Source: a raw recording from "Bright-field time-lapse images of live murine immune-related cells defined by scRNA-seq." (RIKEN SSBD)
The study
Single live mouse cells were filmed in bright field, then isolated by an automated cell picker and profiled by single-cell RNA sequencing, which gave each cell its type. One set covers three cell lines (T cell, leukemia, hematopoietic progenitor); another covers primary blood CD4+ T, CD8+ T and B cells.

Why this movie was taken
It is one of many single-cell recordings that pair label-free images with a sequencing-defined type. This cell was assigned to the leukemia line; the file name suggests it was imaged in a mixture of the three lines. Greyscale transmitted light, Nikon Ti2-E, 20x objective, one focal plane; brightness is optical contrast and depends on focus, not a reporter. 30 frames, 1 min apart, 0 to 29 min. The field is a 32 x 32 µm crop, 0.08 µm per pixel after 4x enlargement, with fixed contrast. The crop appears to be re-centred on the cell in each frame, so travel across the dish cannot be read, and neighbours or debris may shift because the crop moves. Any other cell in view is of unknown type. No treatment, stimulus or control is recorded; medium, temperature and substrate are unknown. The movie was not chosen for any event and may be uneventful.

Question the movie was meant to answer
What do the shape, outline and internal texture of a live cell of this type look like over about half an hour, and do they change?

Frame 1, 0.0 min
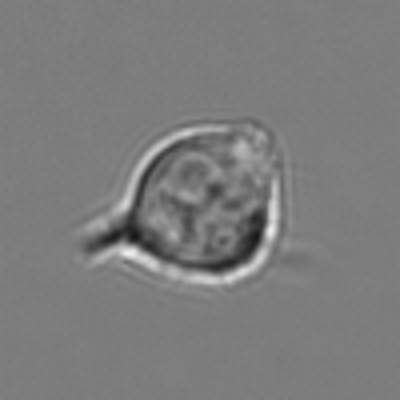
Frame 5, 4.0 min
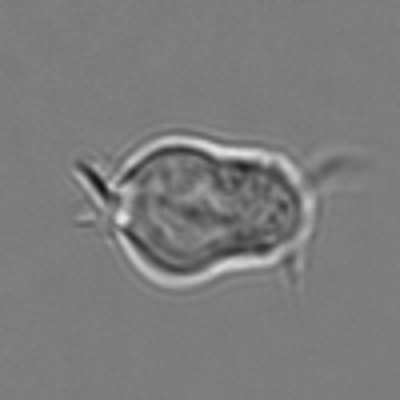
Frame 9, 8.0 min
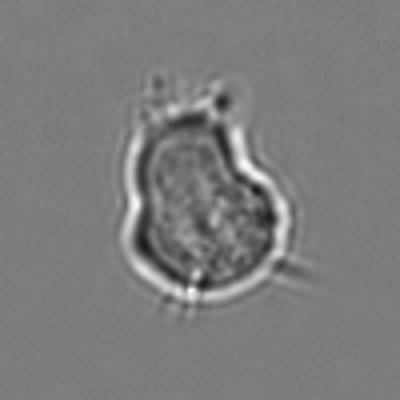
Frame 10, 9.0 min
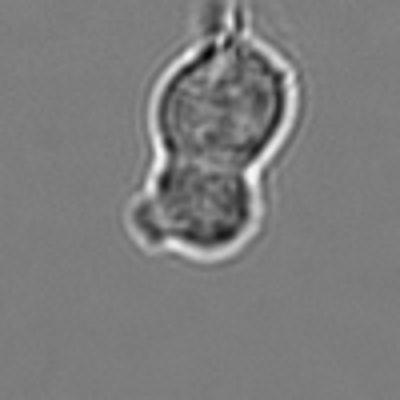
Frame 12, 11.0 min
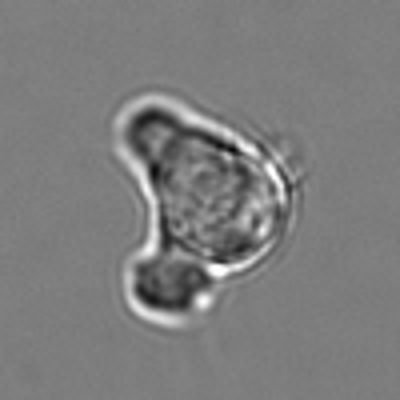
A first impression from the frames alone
A fast amoeboid cell within a line whose other viewed members barely moved. Seen, from the notes: about 6-7 µm/min on average with surges of 13-15 µm/min, against median steps of 1.3 µm/min in two other cells assigned to the line. Inference: the line may contain motile and quiet states, or this cell may have been mis-matched between image and sequence in the three-line mixture. Cell-cycle stage, attachment or drift are other explanations. The paired sequencing makes this unusually testable.

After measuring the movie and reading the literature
One leukemia cell crawled; three sampled sisters stayed
One of four filmed cells assigned to a mouse leukemia line crawled about 195 micrometres in half an hour while the other three stayed within about 12 micrometres, although two of those three were waving similar thin membrane sheets; why only one travelled is untested.

The question was whether this leukemia cell really travelled fast while others of its line stayed put, and whether that means hidden states or a mismatched label. The decisive tests for the second part, gene expression, type-call confidence and adhesion, cannot be run here.

The crop is re-centred on the cell, so its position in the frame says almost nothing. A faint background pattern stays fixed while the crop window moves, and registers the frames. Comparisons between different movies never passed the acceptance rule (0 of 300), and 99 frame pairs closed to 0.27 px. An injected-shift test on small windows was only 68% successful, so two poorly overlapping steps rest on bridging.

The first reader's numbers hold for 1 of 4 leukemia cells: 6.7 µm/min on average, 14.6 at most, along a looping 195 µm path. Tracking the thick body core instead of the outline gives the same result, so shape change is not the source. The travel looks like crawling. It persists from minute to minute, follows the long axis (p 0.010 and 0.0002), and goes fat end first in 14 of 17 or 12 of 16 steps, the latter only marginally significant. A tail and fibre trail behind a ruffled front. Passive jumps do occur in this dataset: one T-cell movie, not formally opened, moved 14.6 µm in its first minute and then stopped.

The other three leukemia cells moved a median 1.4, 1.3 and 0.4 µm/min, spanning at most 11.4 µm after the third minute. Yet two of these three, plate13_83 and plate11_4, throw out broad thin sheets like the fast cell's; plate8_85 is quiet. Neither opened non-leukemia cell shows such sheets, although the progenitor is polarised, and the ruffle score was fooled by debris on the T cell. A label mix-up is therefore less attractive but not excluded.

In these four cells, then, protrusion and travel come apart. Weak grip is a plausible reason and untested. The pattern is already described: human JY B cells reach these speeds, keep individual speed ranges, and protrude without travelling when unattached (PMC5895587). Subclones of one B-leukemia line also differ in migration (PMC9763939).

Four cells cannot show discrete states; a broad continuous distribution fits equally well, and cell-cycle stage is untested. No source paper was found and the record gives no speeds. What remains is one mouse example and a practical point: real speeds can be recovered from these re-centred crops and set against the paired transcriptomes.

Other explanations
1. Ordinary draw from a broad continuous speed distribution, no discrete states (about 60%; compatible with the main explanation). For: lymphoid lines vary widely. Against: no intermediate cell among four, but n is too small to decide.
2. Wrong image-to-sequence pairing or type call (about 10%). For: three-line mixture, no confidence score. Against: similar sheets in 2 of 3 other leukemia cells and in 0 of 2 opened non-leukemia cells; these two were also slow (1.4 and 1.2 µm/min). Weak, because types were sampled by one or two cells, and the progenitor cell is polarised and deforms too.
3. Stage or fluid drift as main cause (about 3%). For: other6 moved 14.6 then 7.8 µm in its first two minutes and then stopped, so passive jumps of this size occur. Against: repeated turns, axis alignment and head-first travel.
4. Cell-cycle stage (about 15% as a contributor): plate11_4 is round, 270 vs 210 µm²; untestable.
5. Registration or tracking artefact (about 1%): closure, null and body-core checks argue against.

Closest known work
Nearest: PMC5895587 (opened, passages): human JY B-cell line on 2D collagen IV or fibronectin. Same: most cells 0-10 or 0-20 µm/min, acceleration/deceleration cycles, individual speed ranges, highly protrusive cells without matrix attachment that barely diffuse. Differs: human B line, known matrix, many cells, no sequencing. Left as new: only the example in a mouse leukemia cell with a paired transcriptome.
PMC9763939 (opened, passages): B-leukemia and lymphoma lines under agarose. Same: protrusive non-migratory cells; HG-3 ROR1+ and ROR1- subclones migrate differently. Differs: human, confined.
PMC3608537 (opened, passages): motile and non-motile T-cell lines by SDF-1α response. Differs: selected, T cells.
PMC7349263 (opened, passages): motility of patient-derived B-ALL cells with drugs. Differs: human, treatment question.
PMC10174686 (opened for keywords, no match; abstract): migratory behaviour coupled to single-cell transcriptomics in mouse airway.
PMC6305572, PMC7655825 (not opened, abstracts): linking live imaging to scRNA-seq.

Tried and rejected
In-crop centroid speeds: rejected as tracker jitter plus tracking lag. First background registration gave NaN from a normalisation error, fixed in a check. Pooled alignment statistic (n 33, each step counted twice) replaced by separate start- and end-frame permutation tests. Annulus ruffle score as a type classifier: rejected, because attached debris inflates it to 6.4 µm² in the sheet-free T cell plate2_83. Trailing fibre as fixed landmark: too faint to exclude stage drift. Bimodality of speed: not testable with four cells. Excerpting: the re-centred crop hides travel and could mislead, but the 3 of 3 slow leukemia controls went through the same crop and registration. One-minute sampling can only shorten the measured path.

